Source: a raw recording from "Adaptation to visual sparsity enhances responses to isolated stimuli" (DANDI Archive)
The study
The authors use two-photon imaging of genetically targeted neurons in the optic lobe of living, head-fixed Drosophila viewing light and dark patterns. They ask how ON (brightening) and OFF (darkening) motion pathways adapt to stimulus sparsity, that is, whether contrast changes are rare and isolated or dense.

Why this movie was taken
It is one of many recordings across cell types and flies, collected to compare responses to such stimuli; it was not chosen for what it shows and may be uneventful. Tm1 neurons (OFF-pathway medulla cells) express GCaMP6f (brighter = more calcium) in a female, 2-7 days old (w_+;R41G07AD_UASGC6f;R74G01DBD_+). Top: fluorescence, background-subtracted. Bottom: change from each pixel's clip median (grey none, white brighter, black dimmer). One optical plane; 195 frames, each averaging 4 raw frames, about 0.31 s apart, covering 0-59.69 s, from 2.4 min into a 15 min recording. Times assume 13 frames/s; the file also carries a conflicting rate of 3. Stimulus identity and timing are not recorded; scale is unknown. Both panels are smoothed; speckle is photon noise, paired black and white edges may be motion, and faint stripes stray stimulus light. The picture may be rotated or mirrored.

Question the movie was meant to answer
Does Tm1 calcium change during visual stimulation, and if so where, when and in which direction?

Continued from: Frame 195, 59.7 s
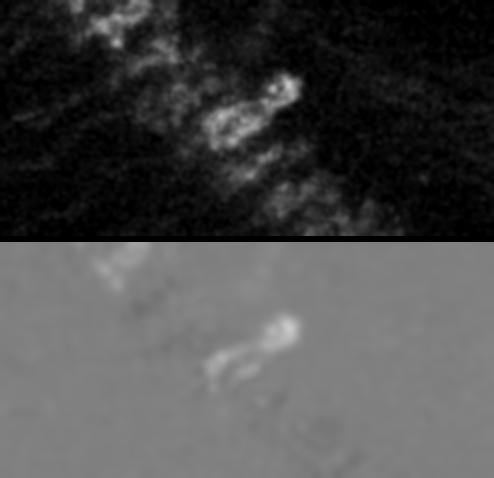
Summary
Tm1 neurons repeat once per column. In other work they are excited by darkening and pass OFF signals to T5 motion detectors. Here GCaMP6f shows calcium rising and clearing in separate Tm1 columns, often in several at once and with little sign of spread between neighbours. The central column starts strongly active and stays high, with brief dips, until about 13 s; it nearly clears at 15.1 s, peaks again near 16.6 s and is quiet by 21.8 s. The rest of the band is mostly low meanwhile. Flanking columns then pulse at 20.9-24 s. Activity is brief and scattered from 25 to 33 s, with pulses at 26.5 and 29.5 s. A neighbour fires at 34.2 s, and nearly the whole band, led by two distant columns, pulses at 40.0 s and clears by 40.6 s. Activity becomes dense at 47-57 s, with two columns beside the centre high at 51.7-53.8 s and the far-end group peaking at 55.4 s. The central tuft is low at 40.9-48.0 s, and the column responds briefly at 56.0 s and again by 59.7 s. Changing OFF input, updated across several patches at once, is the likeliest cause.

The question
The movie answers this partly. Tm1 calcium clearly changes: rises are large, two to four times a column's own median or more, and involve arbors, tips and sometimes neurites. They occur in the central column at 0-20, 56.0 and 59.7 s, its flanks at 20.9-24 s, its neighbour at 26.5, 34.2 and 51.7-53.8 s, most of the band at 40.0, 47.7, 51.4-55.4, 56.3 and 57.5 s, and single columns in between. Falls below median are smaller and clearest in the central tuft at 40.9-48.0 s. Its flat floor there, under a median raised by the early plateau, looks more like rest than an active decrease. Tissue drift is negligible, and small focal shifts do not explain the strong single-column rises. Because stimulus identity and timing are missing, the movie cannot show that light caused any change, or test adaptation to sparsity.

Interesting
1. The central column holds calcium high for most of 20 s, whereas other pulses usually clear within a second or two. In two other Tm1 flies of this dataset no patch stayed 50% above its median for longer than about 6 s. This could mean repeated darkening of its patch, intrinsic depolarisation, or a different cell type labelled by chance, since its tuft reaches farther beyond the band than other terminals. The difference is clear but its cause is not, and the time base is disputed. Identical dark flashes to each mapped receptive field would test it.

2. The central tuft moves opposite to most of the band, not to one neighbour. In the first 20 s it dips as columns on both sides rise, correlating at about -0.7 with several of them; later the opposition is weaker but visible at 40.0, 53.2, 56.3 and 57.5 s. Opposite drive on its patch, wide-field inhibition or brief focal shifts could explain this. In other work Tm1 responses are scaled by luminance pooled over neighbouring columns by wide-field neurons (PMC11450186). My confidence is good for the pattern and low for inhibition, because the tuft also stayed low at 44.3 s beside quiet neighbours. Darkening each patch alone, then blocking GABA or glutamate receptors, would separate these.

3. Single columns seem to hold more than one responding unit. The neighbour's inner arbor fires without its outer tip at 22.8 and 26.5 s, and the tip leads or fires almost alone at 29.5, 40.9 and 48.0 s. The central processes and tuft brighten around a quiet core at 56.0 and 59.7 s, yet the core and one strip flare without the tuft at 51.1 s. Overlapping cells fit best, though separate calcium compartments are possible. Sparse single-cell labelling with volumetric imaging would show which.

